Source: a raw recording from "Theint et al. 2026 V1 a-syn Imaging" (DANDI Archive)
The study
The authors inject primary visual cortex (V1) of Thy1-jRGECO1a mice with alpha-synuclein pre-formed fibrils, which seed aggregates like those of Lewy body dementias, or with a control solution, and image the awake mice through a cranial window over the following months.

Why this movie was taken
It is one of many recordings of spontaneous and visually evoked activity, not chosen for what it shows. Mouse 458, awake and head-fixed, 5 months after injection; fibrils or control is not stated. Two-photon imaging of upper-layer V1. Left: fluorescence of jRGECO1a, a red calcium indicator that brightens in neurons and their processes when they fire; it does not report aggregates. Right: same field, dF/F against each pixel's 30th percentile in this clip, black 0% to white +70%; faint flickering grain is photon noise. By protocol, gratings in one of 8 directions were shown to the opposite eye for 1 s, then 3 s of gray; onsets and directions are not in the file. 150 frames, 0.4 s apart (4 raw frames averaged), 0 to 59.6 s, from the middle of a longer recording. 1.1 µm per pixel. Smoothed and rigidly aligned; motion in depth remains, bleaching uncorrected; possibly rotated or mirrored.

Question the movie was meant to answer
Which cells, if any, change in fluorescence during grating presentation, when, and how strongly?

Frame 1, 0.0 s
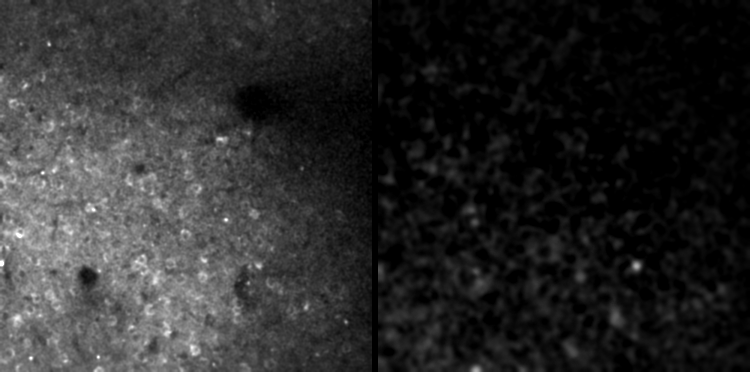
These are upper-layer neurons of mouse visual cortex, probably mostly pyramidal cells given the Thy1 promoter. They appear as small rings because jRGECO1a fills the cytoplasm and is largely kept out of the nucleus, while the haze between them is neuropil, the mesh of dendrites and axons. The dark round and elongated gaps are probably blood vessels, and the dim region beyond the largest one may lie in a vessel's shadow or out of the imaging plane, so silence there says little.

When a neuron fires, calcium enters through voltage-gated channels and jRGECO1a brightens, then fades as calcium is pumped out. In V1 of Thy1-jRGECO1a lines the signal halves within about 0.1 to 0.2 s after the last peak (PMC6181368), so a real response can be nearly gone one 0.4 s frame later. A grating normally drives sparse subsets of cells tuned to its direction. The experiment asks whether that firing changes after alpha-synuclein seeding, though this animal's treatment is unknown and aggregates are invisible here.

At this moment the network is mostly quiet. A cell beside the elongated vessel and another at the field's edge stand clearly above their baselines, and a few somata in the close-up are faintly raised. A bright resting ring alone need not mean firing, since expression differs among cells. With no stimulus marker, one frame cannot tell spontaneous activity from the start or tail of an evoked response.

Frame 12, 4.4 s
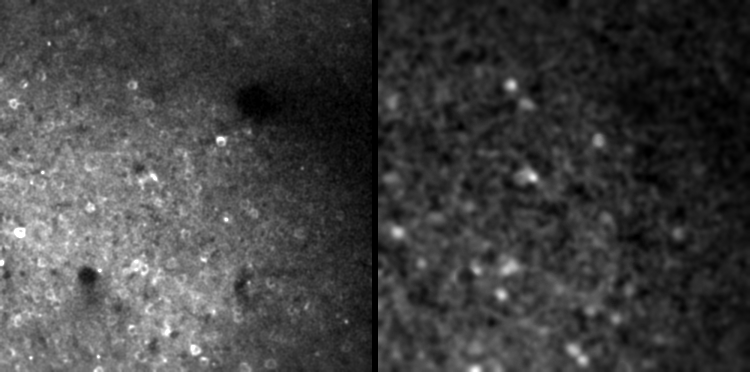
Upper-layer V1 answers twice, 4 s apart, which is the interval the protocol sets between gratings. At 0.4 s about ten neurons peak together, the strongest at the end of the elongated vessel, above that vessel and high in the labelled region. Most have faded by 1.2 s, while the neuropil sinks 8 to 9% below its usual level at 1.2 to 1.6 s. At 4.4 s some fifteen scattered somata rise together, mostly different cells from the first group, and the neuropil climbs about 14% above its usual level. Different cells at the two moments is what two grating directions would recruit, so evoked responses are likely, although two events could still be chance.

Between the two responses, at 2.8 to 3.2 s, two widely separated neurons flare strongly, one of them in the field's corner. Their timing suggests firing during the gray screen.

The shared neuropil rise at 4.4 s probably means many axons and dendrites are active while only some somata fire appreciably. Neuropil is known to respond to gratings and to vary coherently across at least 200 µm of cortex (PMC5519560). Resting rings across the tissue keep their contrast as it happens, so movement in depth is an unlikely cause.

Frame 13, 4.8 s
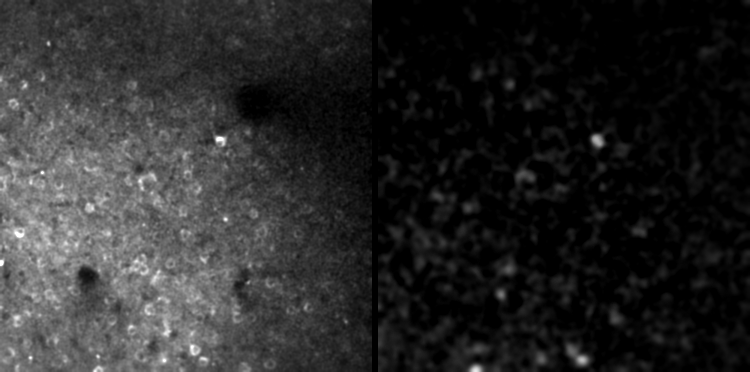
The field-wide rise ends within a single 0.4 s step, leaving only a few neurons clearly above baseline. This speed fits calcium clearance: in Thy1-jRGECO1a lines the signal halves in 0.1 to 0.2 s (PMC6181368), so neuropil and briefly firing somata can lose most of their rise in one step. The round vessel's dark lumen beside bright flanks at 4.4 s also fits neuropil activity, since the lumen holds no sensor. Rings and vessels otherwise stay as they were, so there is little sign that the tissue moved. The cell at the field's side edge and the bright spot in the central pair could therefore have fired briefly, although one frame each cannot prove it.

Other neurons outlast the shared rise and were probably still firing: the neuron below the large vessel grows brighter, and a cell near the bottom edge gains signal while its neighbour stays raised. A smaller soma below the central cluster is fading, as calcium clearance would predict. This sparse set suits the later part of a 1 s grating response.

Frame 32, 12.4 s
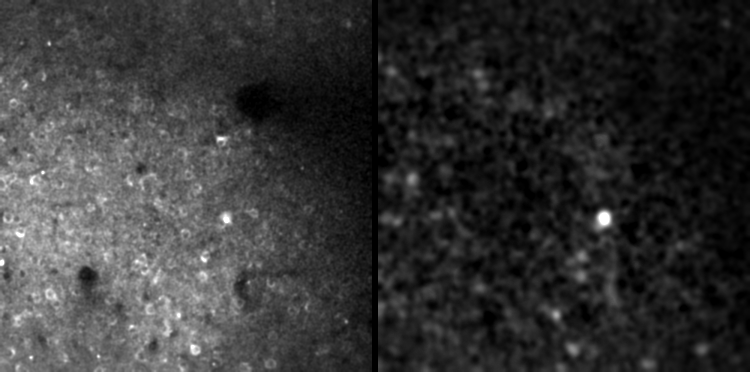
Upper-layer V1 falls into a 4 s rhythm, with population responses at 8.4 and 12.4 s continuing those at 0.4 and 4.4 s. About ten somata are raised each time, with a neuropil rise alongside, and between the two the network is nearly silent at 9.2 to 10.0 s. The spacing equals the grating interval in the protocol, so these are probably evoked responses with onsets near whole multiples of 4 s. A rhythm in the animal's own behaviour is a weaker alternative.

At 12.4 s the neuron above the elongated vessel brightens to the top of the dF/F range. Only a small bright spot marks it at rest, but now its soma-sized body glows. It also fired at 0.4 s and was weak at 8.4 s, as expected of a cell that prefers some grating directions.

Other neurons fire in the gray between responses. Near the middle of the field one builds up at 6.8 s and flares at 7.2 s, and one high in the labelled region reaches the top of the range at 7.6 s and is fading by 8.4 s. The neuron below the large vessel, quiet by 6.0 s, is raised again from 7.6 to 8.8 s, so it probably fires repeatedly.

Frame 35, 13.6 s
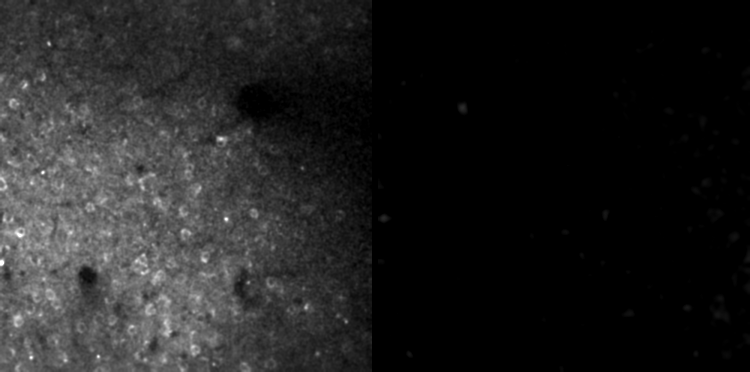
The neuron above the elongated vessel finishes its burst and clears its calcium. It stays bright at 12.8 s after the surrounding neuropil has largely dropped, then is only faintly raised by 13.2 s, leaving its small resting bright spot. That decay in one soma over about 0.8 s suits firing through a 1 s grating.

As it fades, other neurons take over at 13.2 s: one at the field's side edge, one in the upper part of the labelled region and one beside the fading cell. Each rise lasts only a frame or two.

By 13.6 s the neuropil sinks 11% below its usual level across the whole field, the deepest point so far. Similar troughs came at 1.2 to 1.6 s and 9.2 to 10.0 s, each a second or so after a population response. Resting rings hold their place and shape, and small bright puncta, which should not follow calcium, keep their brightness, so neither movement nor a loss of detected light explains it well. Much of the network's ongoing activity is probably suppressed just after the grating ends, perhaps through recurrent inhibition. The sensor is fast enough to show such a pause within one step.

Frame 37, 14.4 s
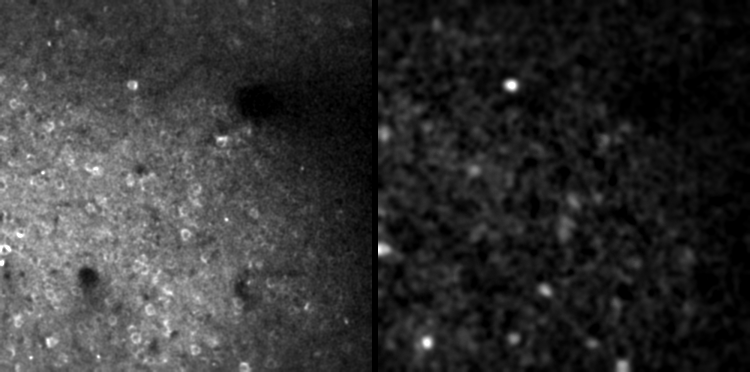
Upper-layer V1 neurons fire again, sparsely but strongly, as the network recovers from the trough. At 14.0 s most of the neuropil is only partly back toward baseline. A soma below the central cluster and a weaker one nearer the bottom edge already stand slightly above it, and both are still raised at 14.4 s, the first more strongly. That two-frame rise makes firing plausible.

By 14.4 s several other neurons light up together: one high in the labelled region, one at the side edge, and others toward the bottom. They are not the cells that lingered at 13.6 s. The upper one and one of the lower ones reach the top of the dF/F range, well above the general recovery, so spike bursts are likely there. The upper one also burst at 7.6 s.

This comes about 2 s after the response at 12.4 s, near the middle of the gray interval if the 4 s rhythm follows the gratings. Spontaneous or arousal-related firing is therefore likelier than a response to a new grating. Resting rings do not fade as these somata brighten, so the cells are probably firing rather than entering the focal plane.

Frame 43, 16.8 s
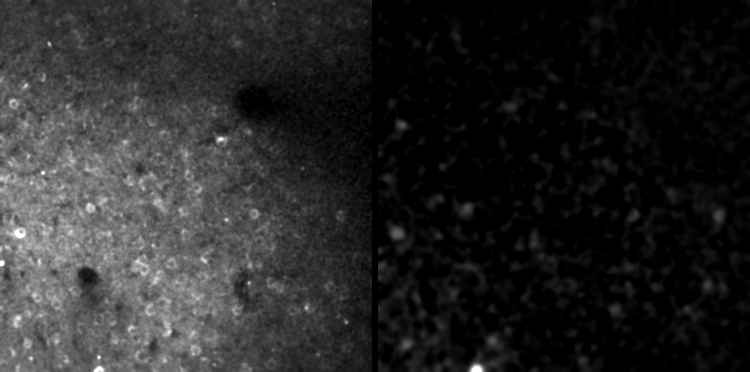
Upper-layer V1 gives another response at 16.0 to 16.4 s, 4 s after the burst at 12.4 s, and again different neurons carry it. About ten somata are raised, including one far out in the dim margin, one near a bottom corner and, at 16.0 s, one at the side edge that also answered at 0.4 and 8.4 s. The cell in the dimmer margin more than doubles the spread of detectable activity and shows that neurons there can respond. The neuron above the elongated vessel, so strong at 12.4 s, is silent, as expected if the grating direction has changed.

In the gray before it, the high neuron from 14.4 s stays bright at 14.8 s, fades at 15.2 s and is gone by 15.6 s, a decay consistent with calcium clearance after a burst. At 15.2 s a neuron just below the round vessel and one in the central cluster rise; both weaken at 15.6 s as a cluster neighbour brightens. The cell below the vessel is modestly raised again at 16.4 s.

At 16.8 s the neuropil and most responding somata fall together, as fast clearance allows. A bottom-edge neuron instead reaches the top of the range, probably firing late in the same response; it was also raised at 4.4 to 4.8 s.

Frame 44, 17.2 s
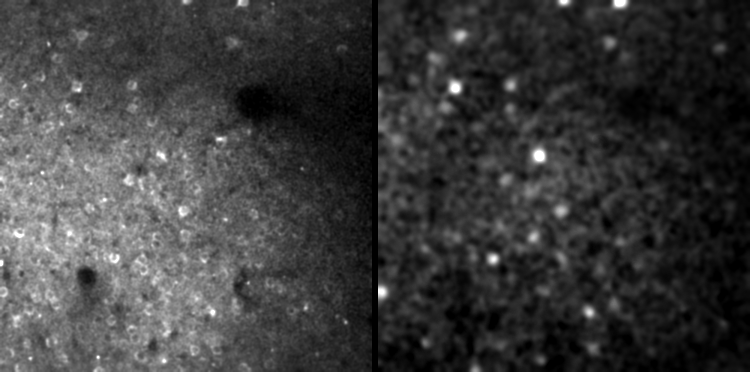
Upper-layer V1 enters its most widespread burst so far. Within 0.4 s about eighteen somata stand out, from the top edge to below the central cluster, and the neuropil rises about 9% above its usual level. Several somata reach the top of the dF/F range, including one high in the labelled region and one near the middle of the field.

This burst is not simply the response at 16.4 s continuing, because most of its cells are new and it comes as that response fades. It falls where the previous cycles were sinking into a trough. It could be an added response to the grating ending, or a spontaneous or arousal-related event. A single occurrence cannot separate these.

The newly bright somata keep dark nuclei, and no resting ring elsewhere clearly loses contrast as they appear, so firing is likelier than a different depth of tissue coming into focus, although a small shift cannot be excluded. The bottom-edge neuron loses most of its signal in this same step, as fast calcium clearance would allow at the end of its firing.

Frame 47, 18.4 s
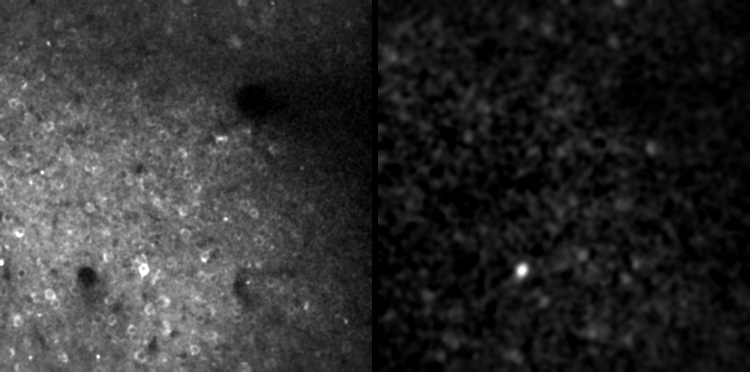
One neuron in the lower central cluster is probably firing through this interval. It rises at 17.6 s, holds at 18.0 s, and is still brighter at 18.4 s, when most of the field has fallen back. With a sensor that halves in 0.1 to 0.2 s, a rise held over three frames means continued calcium entry during repeated spiking.

The widespread burst lasts until 18.0 s with changing membership. Most of the somata bright at 17.2 s are gone by 17.6 s, which fits brief firing and fast clearance, while new ones stand out, so about seventeen are raised at 17.6 s and a dozen at 18.0 s. Two top-edge cells fade in place more slowly, although the frame edge cuts them off. The mid-field neuron lasts only to 17.6 s; the bright spot nearby at 18.0 s is a different cell.

A neuron below the large vessel rises strongly for two frames and is faint by 18.4 s, so a burst is likely. All of this lies between the response at 16.4 s and the next expected 4 s later. The cluster neuron's sustained firing is therefore more likely spontaneous or arousal-linked than a direct answer to a grating.

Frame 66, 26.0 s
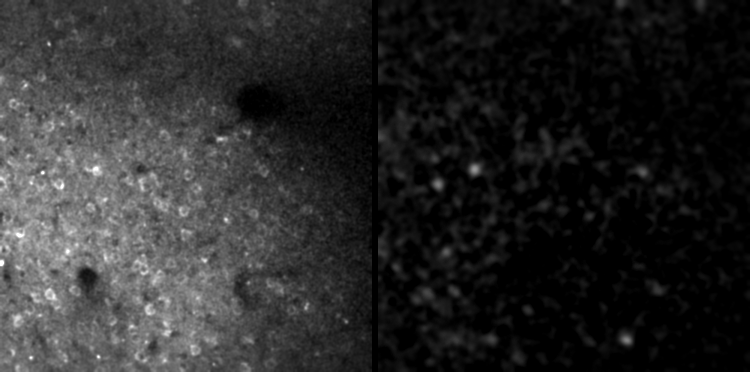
Upper-layer V1 gives a very weak response at 20.4 s, when only two somata stand out, and a clearer one at 24.0 to 24.4 s. The second is led by a bottom-edge neuron that also rose at 4.0 to 4.8 s and 12.0 to 12.4 s, joined by one to the right of the central cluster. Response size differs from one 4 s step to the next, which suggests that few imaged cells prefer the direction shown near 20 s.

The gray intervals hold more of the strong bursts. The lower-cluster neuron is still bright at 18.8 s and back at baseline by 19.6 s. At 21.6 s the neuropil drops 10%, again about 1.6 s into the cycle. A soma in the dim tissue near the top edge flares at 22.4 s and is gone by 23.6 s, when two other neurons reach the top of the dF/F range; one of them also flared in the gray at 2.8 s. At 25.6 s a cell below the large vessel bursts.

At 26.0 s one of the 23.6 s pair is modestly raised again, beside another cell, with a third near the bottom edge. These neurons seem to prefer the gray periods, so gratings may suppress them.

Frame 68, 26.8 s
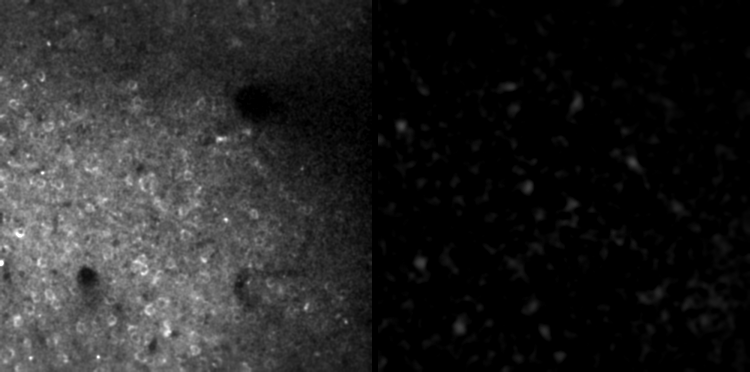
Upper-layer V1 drops back to very sparse activity, with two neighbouring neurons below the central cluster still firing. Both rise together at 26.4 s, to somewhat under half of the dF/F range, and are fainter but still raised in the same places at 26.8 s. The upper one's resting ring stays recognisable throughout, so modest spiking followed by calcium clearance fits well. Their shared onset could reflect common input or similar tuning, but with one event it could equally be chance. It falls about 2 s after the response at 24.4 s, in the gray part of the 4 s cycle, so a grating is not the likely trigger.

The three cells modestly raised at 26.0 s return to near baseline within one 0.4 s step, along with the weak haze. Rises of that size can clear this fast with jRGECO1a, and the resting structure of the tissue does not shift, so the firing at 26.0 s remains plausible. The weak, scattered rises at 26.8 s are too brief to call.

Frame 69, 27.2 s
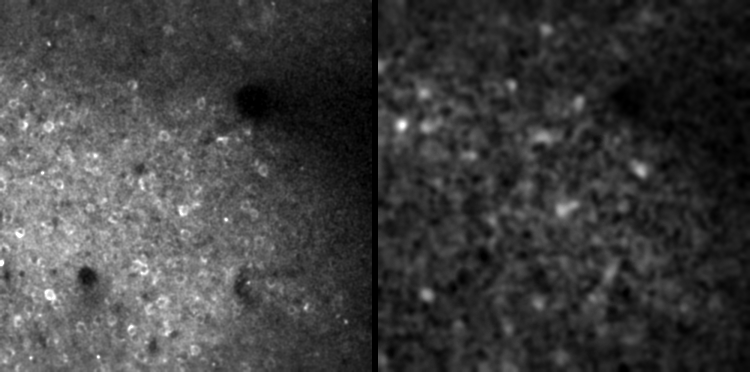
Upper-layer V1 becomes broadly active within one 0.4 s step. The neuropil jumps to about 10% above its usual level across the labelled tissue and into its dim margin, while some fifteen scattered somata stand out, including cells near mid-field, below the large vessel and beside the round vessel. Resting rings elsewhere keep their contrast, so a real rise in activity is likelier than a different layer coming into focus.

The rise comes nearly 3 s after the response at 24.4 s and before the next expected one, so it is probably not the answer to a grating. Neuropil can vary coherently over hundreds of micrometres independently of the stimulus (PMC5519560), and a change in arousal or a movement by the mouse could drive such an event, although neither is recorded here.

The neuron near the side edge was already modestly raised at 26.8 s and now reaches the top of the dF/F range in the same place, as continued spiking would produce. A cell near the large vessel also stays raised. The lower pair no longer stands out, consistent with cleared calcium.

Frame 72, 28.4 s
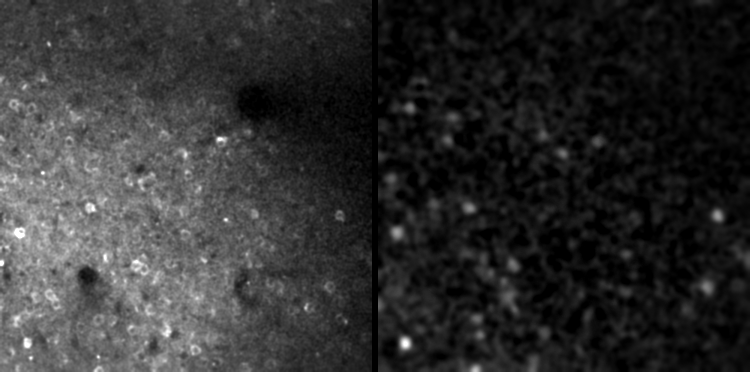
Upper-layer V1 peaks at 27.6 s, when about twenty somata are raised, then hands over to a new response at 28.0 to 28.4 s. In the first event a neuron toward the middle of the labelled tissue has its resting ring in view at 27.2 s, reaches the top of the dF/F range at 27.6 s, and fades in place through 28.0 s to a trace at 28.4 s, as expected of a burst followed by clearance. The mid-field neuron peaks alongside it, and two cells below the large vessel flare at the same time. All of this precedes the next 4 s step, so it is probably spontaneous or arousal-linked. The side-edge candidate at 27.2 s has lost its signal by 27.6 s, which fast clearance allows.

At 28.4 s a neuron in the dim margin has risen over two frames, one near a bottom corner reaches the top of the range, and a side-edge cell brightens within a persistent ring. The same three were raised together at 16.4 s, exactly 12 s earlier, and not prominently at 20.4 or 24.4 s. Shared tuning is the likeliest reason; the two gratings may have had the same orientation and perhaps opposite directions.

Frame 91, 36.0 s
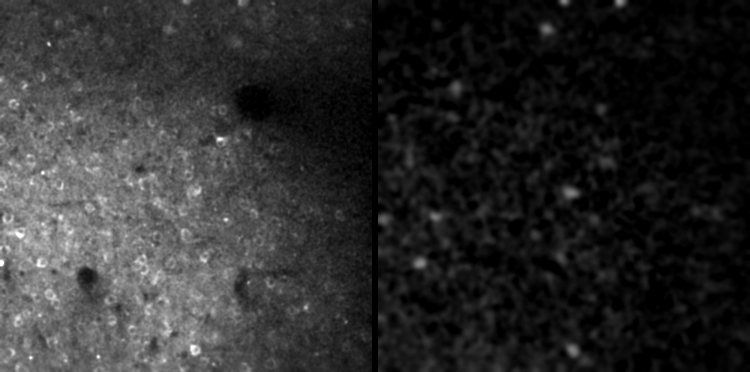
Upper-layer V1 repeats an earlier response almost cell for cell. At 32.4 s about eleven neurons rise together, among them those above the elongated vessel, at its end and high in the labelled region. These were the three strongest cells at 0.4 s, exactly 32 s before. Eight directions at 4 s each take 32 s, so the grating sequence has probably come round to the same direction, and these neurons are tuned to it. A shift in focus would not pick the same tuned set on schedule.

Before that, the side-edge and margin cells from 28.4 s clear, and the neuropil falls about 10% below its usual level at 29.2 to 29.6 s, the usual trough after a response.

A different set works between gratings. Several neurons, including one above the round vessel and one near the top edge, are raised in the gray around 30.4 to 30.8 s and again at 33.6 to 34.4 s, but are quiet at 32.4 s, so gratings probably suppress some of them. The corner neuron flares at 31.6 to 32.0 s, before the response. At 34.8 s the neuropil dips again, this time later in the cycle. At 36.0 s, with the next response due, a bottom-edge cell is modestly raised.

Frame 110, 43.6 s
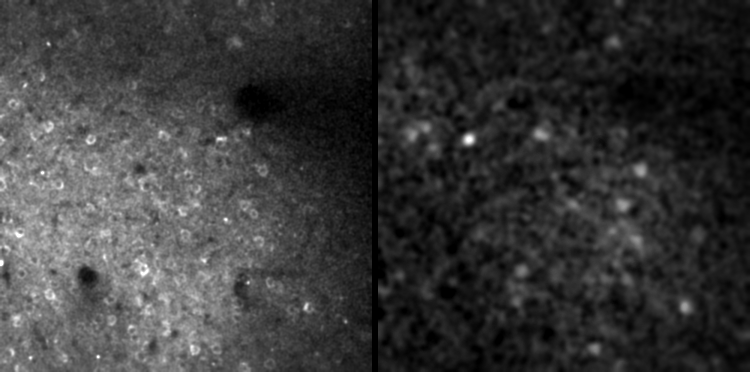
Upper-layer V1 starts this interval with a second matched repeat. At 36.4 s a bottom-edge neuron reaches the top of the dF/F range and stays bright at 36.8 s. The same cell rose at 4.4 to 4.8 s, exactly 32 s earlier, and was much weaker in the responses between, so it is probably narrowly tuned and the same direction has returned. A smaller response at 40.0 to 40.4 s includes the bottom-corner neuron.

Between responses the network falls near silence at 37.2 to 37.6 s. At 38.4 s a soma near the top edge and one below the round vessel are raised. At 41.2 s a neuron just at the end of the elongated vessel rises strongly while the neuropil stays low, so a general light increase cannot explain it and a spike burst is likely.

At 42.4 s three widely separated somata reach or near the top of the range. The one above the round vessel holds at 42.8 s and fades in place by 43.6 s, as calcium clearance would leave it. The neuropil climbs to about 6% above its usual level by 43.6 s, when a neuron high in the labelled region takes over. Vessel outlines stay within their usual variation, so activity just before the next response is the simpler reading.

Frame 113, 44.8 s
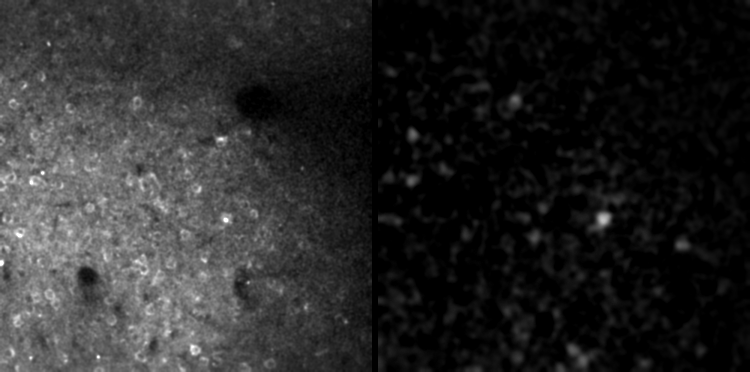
Upper-layer V1 gives its next response at 44.4 s, again matching an earlier one. The neuron above the elongated vessel reaches the top of the dF/F range, as it did at 12.4 s, exactly 32 s or one full set of eight directions before, and some fifteen somata are raised with it. It again swells from a small bright spot to a soma-sized glow and is still raised at 44.8 s as the rest of the field darkens. The cell high in the labelled region that answered at 0.4 and 32.4 s joins in, 12 s after its last response, so the two gratings may share an orientation. Tuned, evoked firing is the likeliest explanation.

A bottom-edge neuron, modestly raised at 43.6 s, peaks at 44.0 s and fades by 44.8 s, with its ring in view throughout. It too rose at 12.0 to 12.4 s. A side-edge cell is raised at 44.4 s, as it has been in most responses whatever the slot, so it seems broadly tuned.

The neuron bright high in the labelled region at 43.6 s, a different cell, dims at 44.0 s and is gone by 44.4 s, and the neuropil falls partly back, both consistent with clearance.

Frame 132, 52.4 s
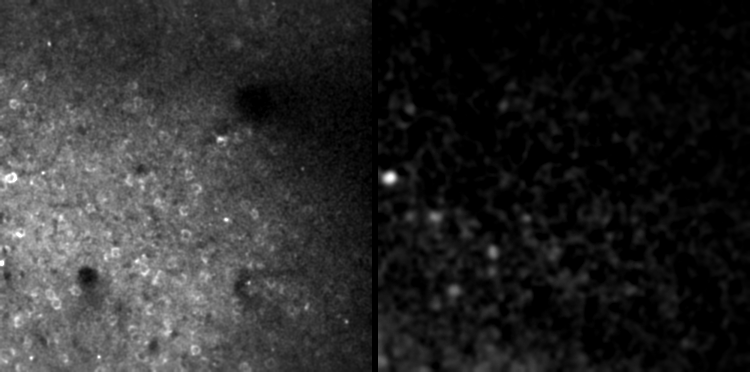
Upper-layer V1 repeats another earlier response at 48.4 to 48.8 s. The bottom-corner neuron, the cell in the dim margin and the side-edge ring rise together, as they did at 16.4 s, exactly 32 s before, and at 28.4 s. A bottom-edge neuron follows at 48.8 s as it did at 16.8 s. The same tuned set returning with the eight-direction cycle makes evoked firing likely. At 52.4 s the response is weak, with a single side-edge neuron bright, just as few cells answered at 20.4 s, 32 s earlier; perhaps few imaged cells prefer that direction.

In the gray intervals a soma near the top edge bursts from 45.6 to 46.4 s, then three widely separated neurons reach or near the top of the dF/F range at 47.2 s; two of them have burst in earlier gray periods. From 49.6 to 50.8 s two neurons on the side of the field away from the large vessel burst in turn, both reaching the top of the range. A central-cluster neuron is raised at 50.8 to 51.2 s, with a ring at its site before and after.

The 52.4 s side-edge cell brightens as a whole ring while its surroundings stay near baseline, and it has risen in many earlier responses, so strong firing is well supported.

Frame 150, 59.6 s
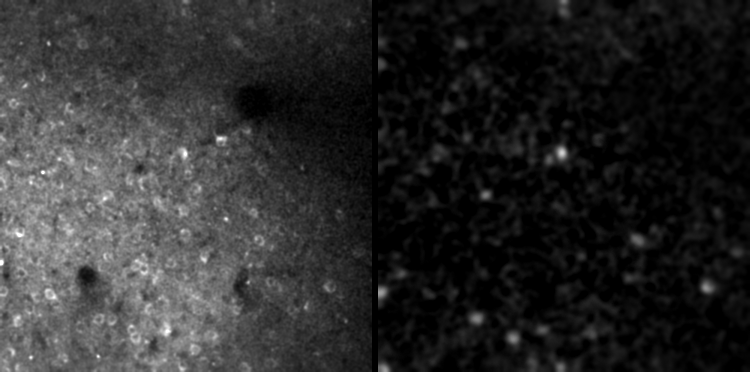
Upper-layer V1 ends the clip still alternating between grating-timed responses and gray-period firing. At 56.0 to 56.8 s a bottom-edge neuron fills with signal and stays at the top of the dF/F range for about a second, then is weak at 57.2 s. Its ring is in view before and afterwards, so heavy spiking followed by clearance is likely. At 56.4 s the neuron above the elongated vessel joins it, with another beside the central cluster. The bottom-edge and cluster-side cells also answered at 24.0 to 24.4 s, exactly 32 s before, so these are probably tuned, evoked responses. The neuron above the vessel did not stand out then, so responses vary from trial to trial. The side-edge cell from 52.4 s rises again at 56.0 s, one 4 s step later.

In the gray, two neurons flare at 52.8 and 53.2 s, when about eighteen somata are raised, and the neuron above the round vessel is raised repeatedly between 53.6 and 56.0 s but quiet by 56.4 s. The mid-field neuron bright at 58.4 s already had a ring at 56.0 s, making firing plausible; its close neighbour, which flared at 54.8 s, is a different cell.

At 59.6 s other somata are raised, but their decay cannot be followed.

